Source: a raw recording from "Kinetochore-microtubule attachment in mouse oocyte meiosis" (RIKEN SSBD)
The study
The authors ask how the stability of attachments between kinetochores and spindle microtubules is regulated in space and time during meiosis I in mouse oocytes. The proteins they consider include Aurora B/C kinase, PP2A-B56 phosphatase, Cdk1 and BubR1.

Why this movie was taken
It is one of a set of oocytes expressing mEGFP-BubR1, wild type or a mutant (the archive names 3A), filmed to compare the versions. The caption says this oocyte's version is not recorded; the file name reads "BubR1-CAD", which the record does not explain. Left: confocal fluorescence, a maximum projection of 17 planes 1.5 µm apart, so depth is lost; green is mEGFP-BubR1, magenta is H2B-mCherry (chromosomes). Right: transmitted light, middle plane only. Field 30 µm, 0.068 µm per pixel; 65 frames about 15 min apart, 0 to 958.5 min. The stage at the start is not recorded. Twenty frames are missing and black. Whole-field jumps are probably microscope re-centring. Images are smoothed (gamma 0.8), with fixed contrast per channel, so a weak channel may be mostly background; bleaching is uncorrected. The recording was not chosen for its content and may be uneventful.

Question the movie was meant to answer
Where is this version of BubR1 found relative to the chromosomes over time, and how do the chromosomes behave?

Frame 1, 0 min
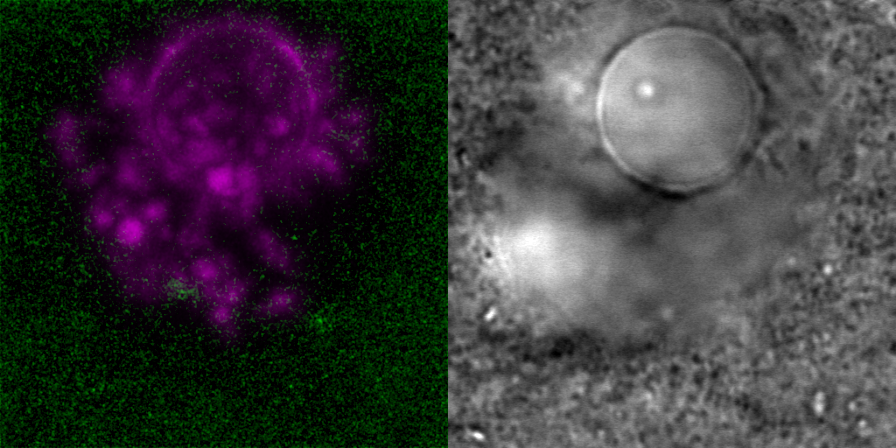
This is a fully grown mouse oocyte, still arrested in prophase of meiosis I. The smooth area free of granular cytoplasm, roughly 23-25 µm across, is the germinal vesicle, its large nucleus. The sphere about 11 µm wide inside it is the compact nucleolus typical of such oocytes. H2B-mCherry marks chromatin as a partial rim around the nucleolus and as diffuse clumps through the nucleoplasm, so the bivalents have not yet condensed into separate bodies, and there is no sign of a spindle.

Normally, rising Cdk1 activity dissolves the nuclear envelope, chromosomes condense, and microtubules assemble a spindle without centrosomes. Kinetochores then make attachments that are at first unstable and often wrong. Aurora B/C phosphorylation loosens them; BubR1, a checkpoint protein at kinetochores, recruits PP2A-B56, which opposes that phosphorylation and helps stabilise them. In the 3A mutant, less PP2A-B56 reaches kinetochores [PMC12214816]. Homologues separate at anaphase I, and one set leaves in the polar body.

The experiment asks where this BubR1 version, whose identity is unrecorded, goes and whether chromosomes align and segregate. The intact nuclear envelope keeps mEGFP-BubR1 out: its signal is weak in the cytoplasm but close to zero over the germinal vesicle, except for two faint patches near the nuclear edge, possibly small protein accumulations. Most of the protein therefore has no access to the chromosomes yet, and kinetochore recruitment, if it occurs, should become apparent as meiosis resumes.

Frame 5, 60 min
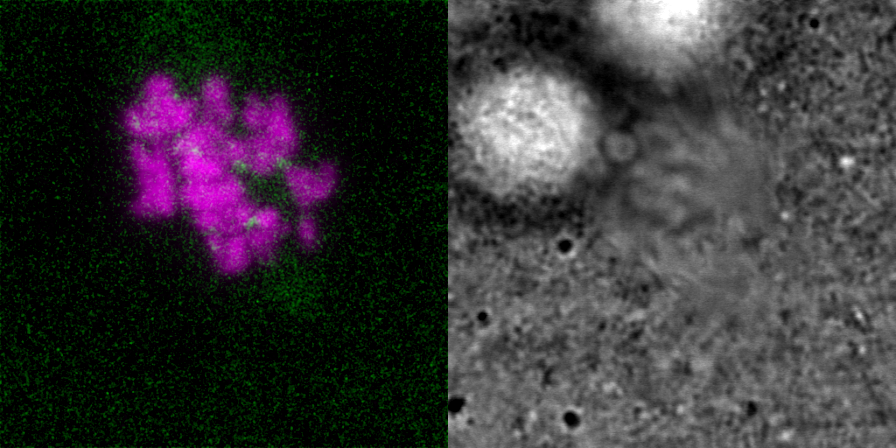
The oocyte has resumed meiosis: its germinal vesicle broke down between 30 and 60 min. At 30 min the nuclear boundary and large nucleolus were still sharp; by 60 min both are gone, and a smooth, granule-poor zone remains around the chromosomes. This fits rising Cdk1 activity, which in other work disassembles the lamina, pores and nucleolus, and drives condensin-dependent compaction.

The chromatin clumps have become thick, bright bodies gathered within about 14 µm, so the bivalents have condensed and drawn together, though many overlap in projection. They form an irregular cluster, not a plate. Early microtubules are probably collecting around them, but are unlabelled here.

With the envelope gone, mEGFP-BubR1 is no longer shut out of the chromosome area. It now shows a few faint spots among the chromosomes, absent before, consistent with recruitment to newly assembled kinetochores; the weak signal cannot confirm that every kinetochore is loaded. Diffuse haze on two sides of the cluster could be protein near forming poles or cytoplasmic accumulations.

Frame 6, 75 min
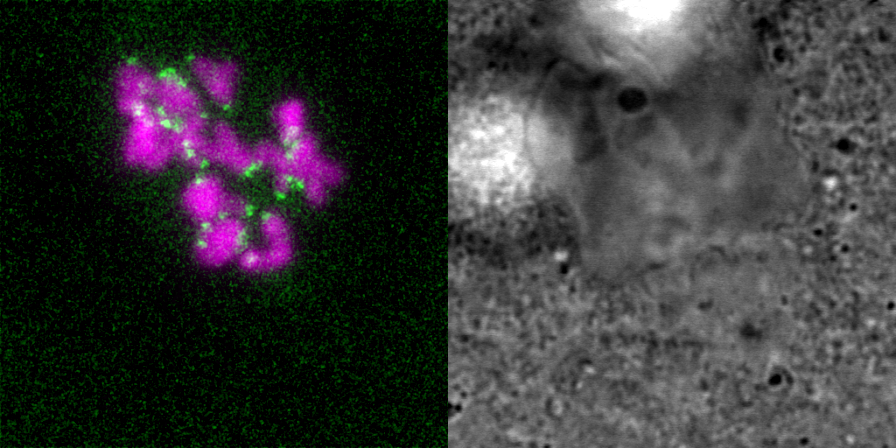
The kinetochores have now clearly loaded mEGFP-BubR1: in 15 min the few faint spots became dozens of distinct puncta, many in small clusters on chromosome edges or in the gaps between chromosomes. This firms up the earlier tentative reading and shows that this version can localise to probable kinetochores. In other work, Mps1 and Bub1 signalling recruits BubR1 to kinetochores lacking stable attachments, so strong loading fits early prometaphase. Continued synthesis of the tagged protein could also raise the signal.

The bivalents remain unaligned but have separated into clearer bodies with gaps between them, including one looped shape that could be a single bivalent or two overlapping. Further compaction and pushing by growing, unlabelled microtubules probably contribute. The two BubR1 hazes beside the cluster are less distinct, which weakens the idea that they marked poles.

Thin curved lines now edge the smooth zone, so some envelope-derived membrane may persist after breakdown, although a focus shift may have revealed it.

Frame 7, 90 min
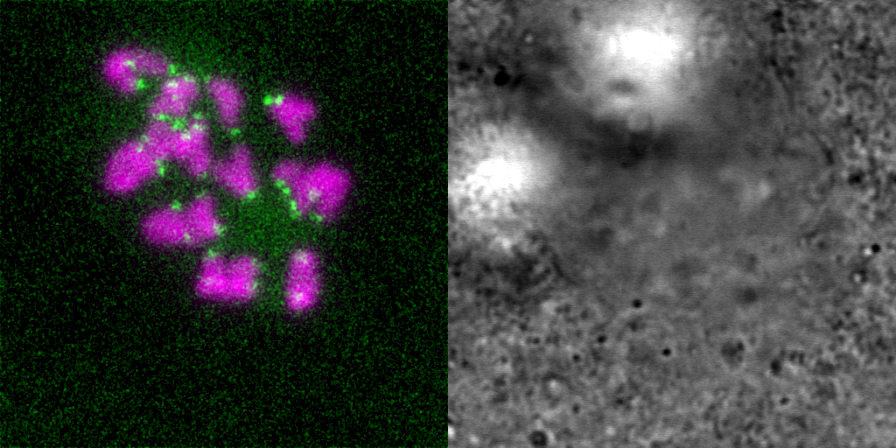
The bivalents have individualised and moved outward: the crowded cluster of 75 min has opened into about ten chromatin bodies spread over roughly 22 by 15 µm, up from about 18 by 12. Mouse oocytes have 20 bivalents, so several must still overlap in projection. Other work shows acentrosomal microtubules growing into a ball that carries bivalents to its surface. That probably drives this spreading, along with condensation, though no spindle is labelled.

BubR1 stays on probable kinetochores. Many puncta sit at the tips or edges of bodies, as expected for telocentric mouse chromosomes, and several, including a row on one side, face a chromosome-free space. A diffuse BubR1 haze fills that space, perhaps protein enriched among early spindle microtubules or simply soluble protein where chromatin is absent. Some inward-facing kinetochores would suit contact with a central microtubule mass, but persistent BubR1 suggests attachments are not yet stable. No metaphase plate has formed.

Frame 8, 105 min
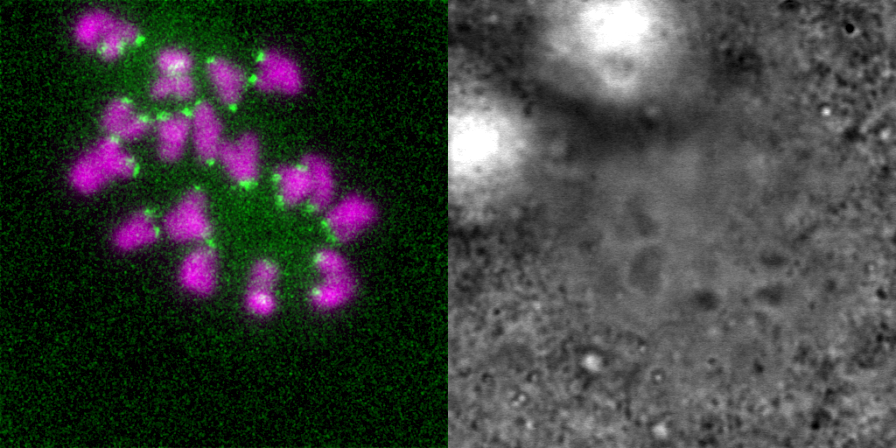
The bivalents are still moving apart and individualising: about 16 chromatin bodies can now be told apart, up from about ten, and the group's long axis has grown from roughly 22 to 27 µm. The strongest explanation remains outward pushing by a growing microtubule mass, although rotation of the group could also widen its projection. Several lower bivalents now show as dark ovals in the single transmitted-light plane, so they sit at a similar depth around the chromosome-free space.

mEGFP-BubR1 stays bright on probable kinetochores, many of which face that space. One C-shaped bivalent carries a punctum at each end, both on its inward side, probably the kinetochore pairs of two homologues joined by a crossover. Such bivalents are not yet stretched between opposite poles. The haze persists as the space opens, which fits spindle enrichment but does not exclude soluble protein. Without alignment or BubR1 loss, this remains early prometaphase.

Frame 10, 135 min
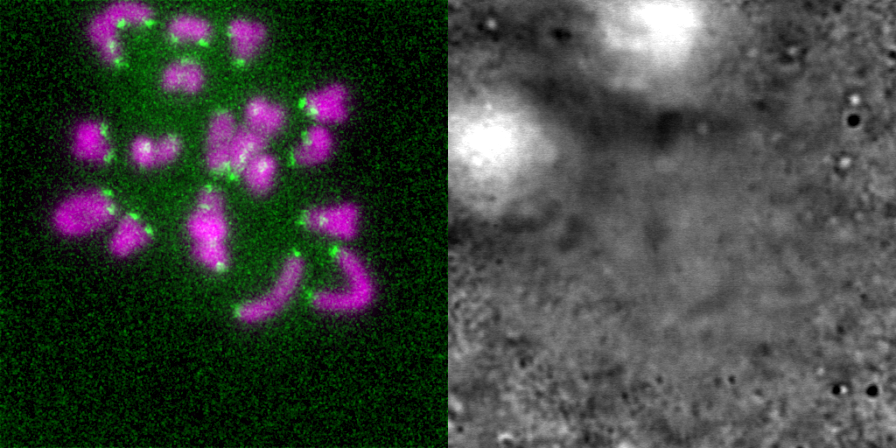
The bivalents are now almost fully individualised and many have settled at the edge of a rounded territory, with about 18 chromatin bodies distinguishable. Outward spreading has slowed: the group's long axis is still about 27 µm, while its width has grown from about 17 to 19 µm, so it is rounder. This fits bivalents lodging on the surface of a microtubule ball. The few in the middle may lie on its near or far side, since depth is lost.

Most peripheral bivalents carry paired mEGFP-BubR1 puncta on their inward side, so their probable kinetochores mostly face the ball. The haze fills this interior and falls off sharply beyond the chromosomes, which strengthens the case for spindle-associated protein, although soluble protein confined to the organelle-free zone could look similar.

One slender bivalent, about 6 µm long, has a punctum at each end, as if its homologues were being pulled apart. That may be early, transient stretching or simply a different view. BubR1 remains at both ends, so stable biorientation is not shown. No axis or plate is evident.

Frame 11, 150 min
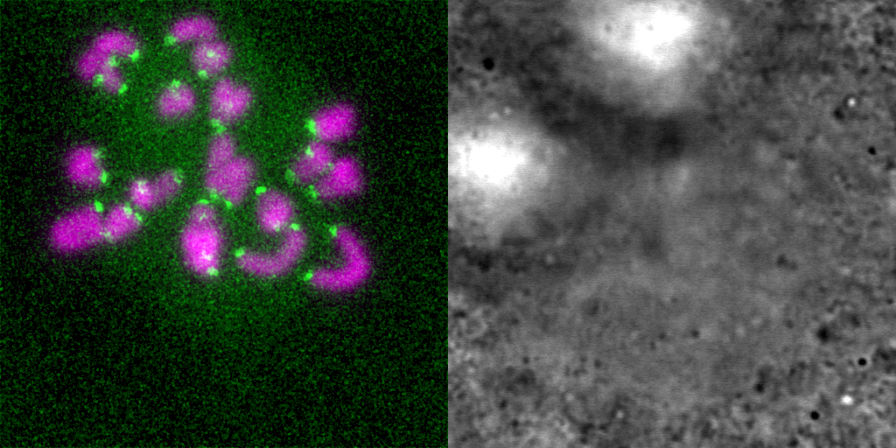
The bivalents are now rearranging within their territory rather than spreading. The group is still about 21 µm wide but has shortened from roughly 22 to 19 µm, mainly because lower bivalents moved inward, and the crowded central set has loosened. Unlabelled microtubules or kinetochore-linked motors probably drive these uneven movements of a few micrometres; a tilt of the group could also shorten its projection.

The slender bivalent's apparent stretch proved transient: it has bent into a U, with one end moving inward by about 4 µm and both BubR1 puncta now facing the interior. It was therefore not held under lasting opposite pulls, and both homologues may now engage the same microtubule mass. A thicker central body still has puncta at opposite ends, but could be two overlapping bivalents.

mEGFP-BubR1 remains strong on probable kinetochores, and its interior haze persists. With no common axis or plate, this still looks like prometaphase before stable biorientation.

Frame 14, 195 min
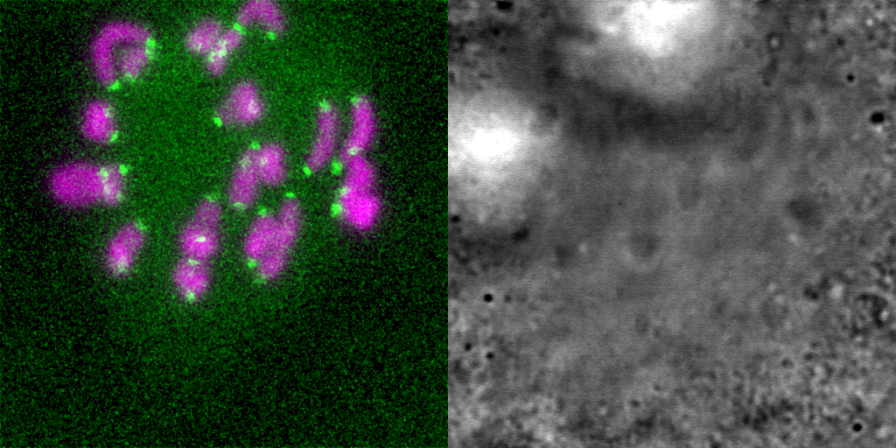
Some bivalents now appear to be coming under opposing pulls, probably as the microtubule mass begins to become bipolar. Shapes changed little up to 165 min. By 195 min, several bivalents on the right and lower sides are elongated, with mEGFP-BubR1 puncta at or near opposite ends and broadly similar orientations. The clearest is a slender one whose puncta lie about 4.6 µm apart, as expected if its homologues are drawn toward different poles while a crossover holds them together. Rotation or overlap could mimic this in projection, and the earlier slender bivalent bent back, so lasting biorientation is unproven.

The response is uneven: bivalents on the left still point their kinetochores inward, one of them C-shaped. They partly ring a wider chromosome-free space filled with BubR1 haze, and the group remains about 22 µm across without a plate. BubR1 persists even on stretched bivalents, so tension, if present, has not cleared this version from kinetochores. This still looks like prometaphase.

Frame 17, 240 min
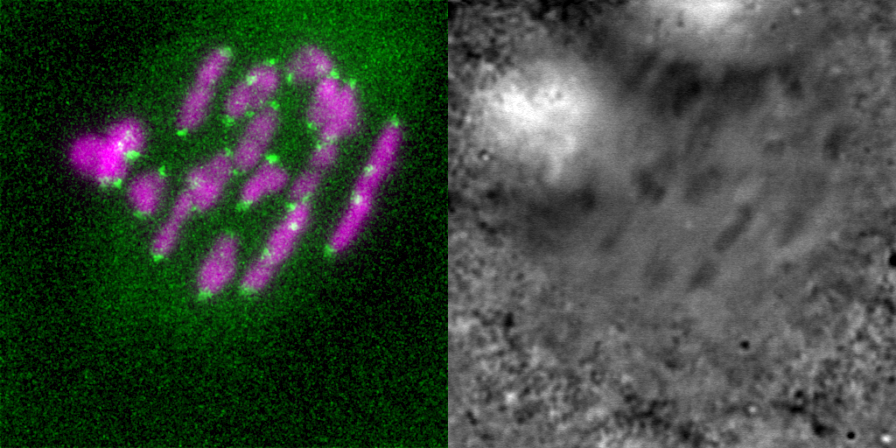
The oocyte's spindle is probably becoming bipolar, and most bivalents have now been drawn out along one shared axis. At 210 min only those on the lower and right sides were elongated and roughly parallel, and the central space was still open. By 240 min that space has been filled by bivalents, and most bodies lie parallel, with mEGFP-BubR1 puncta at opposite ends. One is about 6 µm long, as expected when homologues joined by crossovers are pulled toward opposite poles. This strengthens the opposing-pull reading at 195 min. The longest body, over 9 µm, carries two extra internal puncta, so it is probably two overlapping bivalents.

The BubR1 haze extends past both ends of the group along this axis, consistent with spindle association. Alignment is incomplete: bivalents remain staggered over about 13 µm, and a tangled cluster at the left edge keeps its puncta facing inward, perhaps without opposing attachments. BubR1 persists on stretched bivalents, so the pull has not removed it.

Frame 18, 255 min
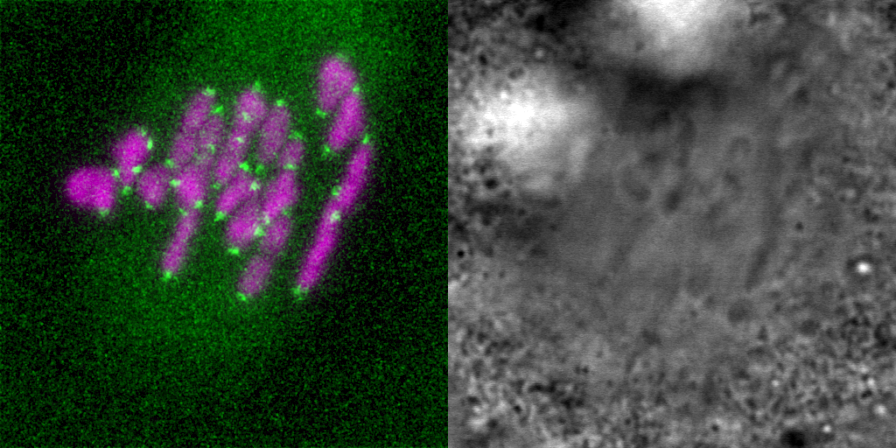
The oocyte is probably beginning to congress its bivalents on an increasingly bipolar spindle. Most of those in the middle have moved closer together, closing the gaps seen at 240 min, and still lie roughly parallel with mEGFP-BubR1 puncta at opposite ends. Kinetochore pulling and sliding along bundled, unlabelled microtubules could bring them inward, though a change in viewing angle could also crowd the projection.

Progress is uneven. The middle four-fifths of the chromatin now covers about 10 µm of the shared axis, down from about 12.5 µm, but the whole group still spans about 18 µm, so there is no plate. The tangled cluster on the left has opened into two more distinct bodies, which remain compact and off to the side, with most puncta still toward the group, so they are probably not yet under full opposing pull. On the right, the long body now spans about 10-11 µm and keeps its internal puncta, supporting two bivalents end to end.

BubR1 remains bright at both ends of stretched bivalents, and its haze still extends beyond the group along the shared axis. Alignment is therefore starting without visible loss of this version from kinetochores.

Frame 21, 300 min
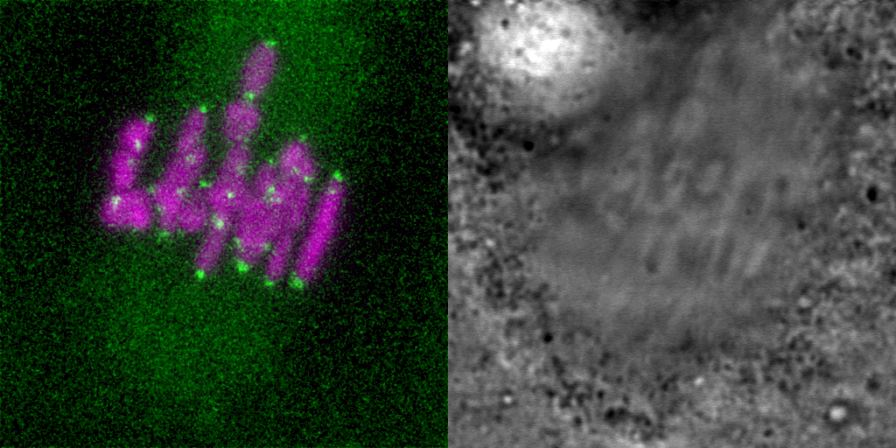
The oocyte has gathered most of its bivalents into a loose belt across the probable spindle, although there is still no tight plate. Congression was fast: the middle four-fifths of the chromatin shrank from about 10 µm of the shared axis at 255 min to 8 µm by 270 min, and has held there, while the group narrowed across the axis from roughly 19 to 16 µm. The long right-hand body shortened within 15 min into overlapping bodies side by side, which supports two bivalents end to end that slid past each other. Microtubule pulling and sliding probably drive this.

Laggards remain. One bivalent has moved well out toward one pole, so the group's full length along the axis grew from about 14 to 16 µm after 270 min; it carries mEGFP-BubR1 at both ends, so it may be stretched without being centred. The off-axis bodies on the left have joined the belt's edge; one now lies nearly along the axis, while the other stays compact.

BubR1 remains bright at the outer ends of aligned bivalents, so alignment has not cleared it. Its haze forms two lobes flanking the belt, strengthening the case for spindle association.

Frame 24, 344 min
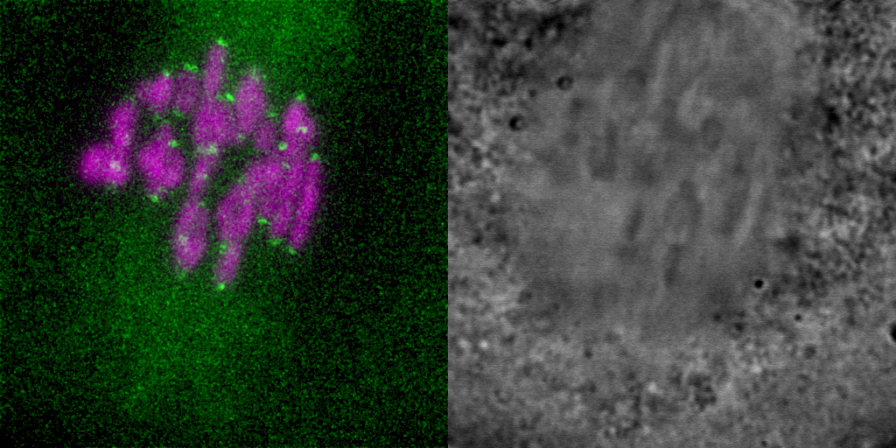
The oocyte is largely holding its loose belt rather than tightening it into a plate. Along the probable spindle axis, the middle four-fifths of the chromatin covers about 9 µm, against 8 µm at 300 min, and the whole group still spans about 16 µm. Within the belt, however, the bivalents have been reshuffled: several lie toward one pole, others toward the opposite pole, and a gap has opened between them. Pulling and sliding by unlabelled microtubules, with attachments still being remade, probably shift them back and forth. Tilting of the belt toward the viewer could also open it into this partial ring, and would help explain why the slender right-hand bivalent looks shorter, about 6.5 µm instead of nearly 8.

Many central and right-hand bivalents still lie roughly along the axis, so opposing pulls probably persist. On the left, the compact body remains off to the side.

mEGFP-BubR1 remains at many bivalent ends, but fewer puncta are bright, about 19 against 25 at 300 min; overlap, bleaching or depth could explain that as well as gradual removal. The two flanking haze lobes persist, suggesting that the spindle remains bipolar despite the disorder.

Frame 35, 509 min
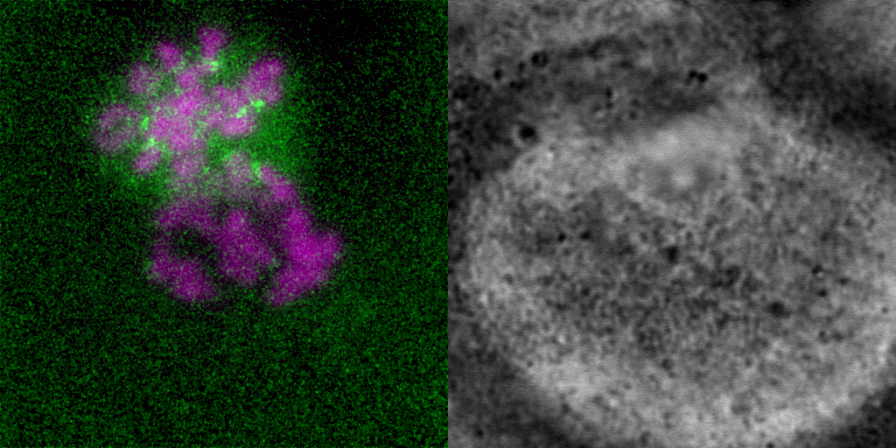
The oocyte has completed anaphase I and apparently extruded a polar body. mEGFP-BubR1 dimmed while the bivalents were still only loosely aligned: about 20 puncta stood out at 374 min, about a dozen faint ones at 404 min, and none by 419 min, when the homologues had separated into about 30 smaller bodies over about 21 µm of the spindle axis, up from 14. That order fits checkpoint silencing, then APC/C activation and separase cutting arm cohesin. Mouse meiosis I can proceed despite misaligned bivalents [PMC3898714]. Several bodies still lay between the two sets, so segregation was probably staggered; errors cannot be scored.

By 434 min the sets were cleanly apart, about 15 µm centre to centre with a clear gap. The outer set had come within about 2 µm of the cell edge, from 14 µm at 404 min, and a lobe bulged around it, as expected when the anaphase spindle is driven into the cortex [PMC6168559]. BubR1 haze surrounded the inner set, still without puncta.

The next 75 min are unseen. The outer set now lies as clumped chromatin without clear BubR1 puncta, overlapping an oval cell about 29 µm wide, probably a large polar body. The inner set has individual chromosomes with bright BubR1 puncta and surrounding haze, suggesting that retained kinetochores have reloaded it for meiosis II. This return argues that the loss was not mainly bleaching.

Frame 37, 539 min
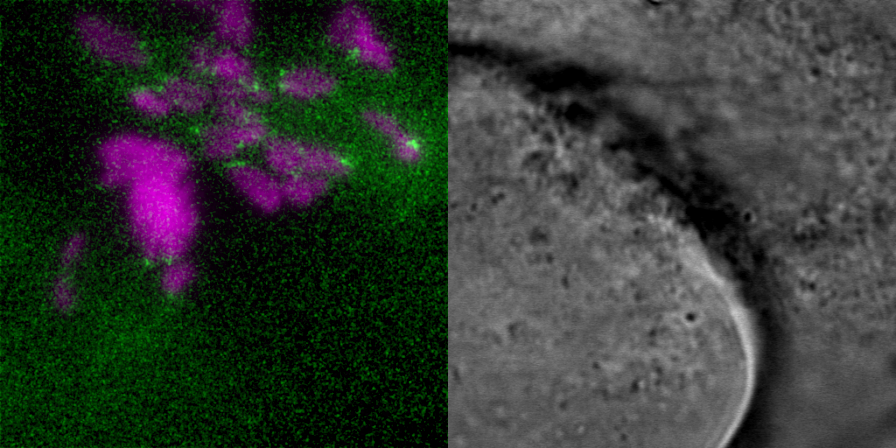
The oocyte is now dispersing its retained chromosomes instead of gathering them on a meiosis II plate. They spread from about 13 to 19 and then 23 µm, with some reaching the field edge. mEGFP-BubR1 haze fills gaps between them, so a new microtubule array may be pushing them apart as in early prometaphase I; a turn of the cell could exaggerate this. BubR1 puncta were most numerous at 524 min, about 20 against 14 at 509 min, so kinetochore loading was still rising; about 11 stand out now, though chromosomes leaving the field may lower that count. They face different directions, so there is no sign of common biorientation.

The other set has collapsed, mostly by 524 min, into one brighter, denser mass about 7 by 9 µm, with a few outlying bodies. It lies in the smooth-edged cell across a now deep cleft, supporting its identity as the polar body, though it looks large. Compaction could reflect chromatin clumping or early degeneration. A few faint puncta now show beside this mass, so the polar-body chromatin may have regained a little BubR1.

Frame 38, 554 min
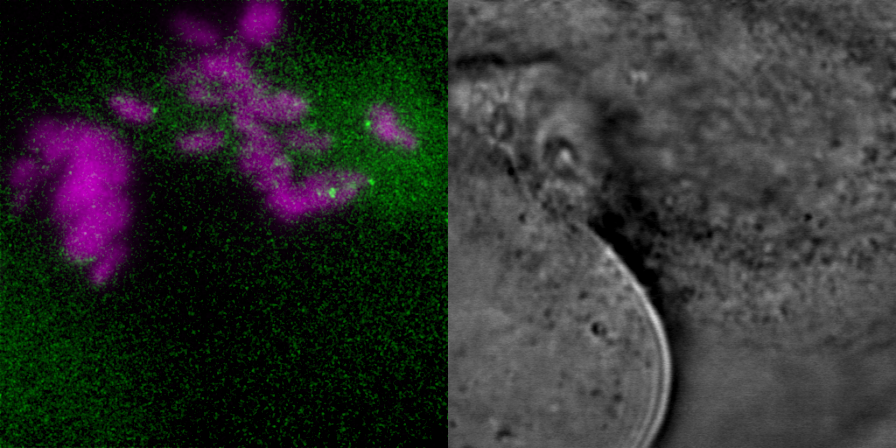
The oocyte's retained chromosomes have stopped dispersing: many now overlap in an irregular band about 12-14 µm long, while a few remain scattered and some sit at the field edge. The scattering was therefore brief. Unlabelled microtubules may be drawing them together, but cell turning could crowd the projection equally well, and there is no clear plate.

The main retained group now lies farther from the polar-body chromatin, with the gap widening from about 3 to 9 µm. Because the cells also shifted together, this may be rotation rather than active transport. Two chromosomes remain between the groups, near the cleft; their final cell cannot be assigned.

mEGFP-BubR1 marks only a few bright chromosome tips. Its haze is strongest on the oocyte side away from the polar body, perhaps around a spindle. The polar-body mass stays clumped and mostly BubR1-poor, but looks slightly broader and less intense, so compaction has not progressed.

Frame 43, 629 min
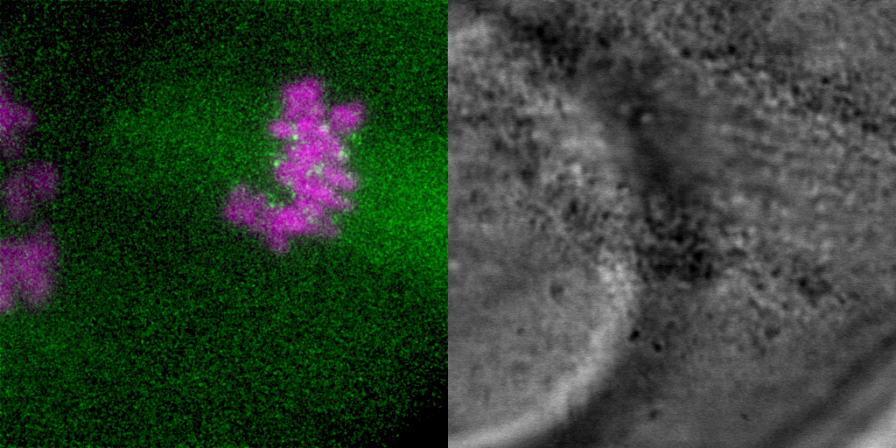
The oocyte now appears to be building a meiosis II spindle and congressing its retained chromosomes. The loose, partly scattered set has become an irregular plate about 12 µm long and 5-6 µm thick, with one short tail. mEGFP-BubR1 haze formed a second lobe on the polar-body side, clear by 614 min, so two lobes now flank the plate, as expected if the spindle became bipolar. This makes active gathering more likely than rotation alone. BubR1 puncta persist, several on opposite faces, so many attachments may still be maturing.

Chromosomes near the cleft briefly formed a chain reaching toward the polar-body chromatin at 584-599 min, then drew back into the retained group by 614 min, suggesting that they belong to the oocyte. The outlier beyond the opposite side left view and cannot be assigned.

The polar-body chromatin opened from one mass into clumps about 10 µm apart, so it was not irreversibly collapsing. Unlabelled microtubules might have separated them, but fragmentation is equally possible.

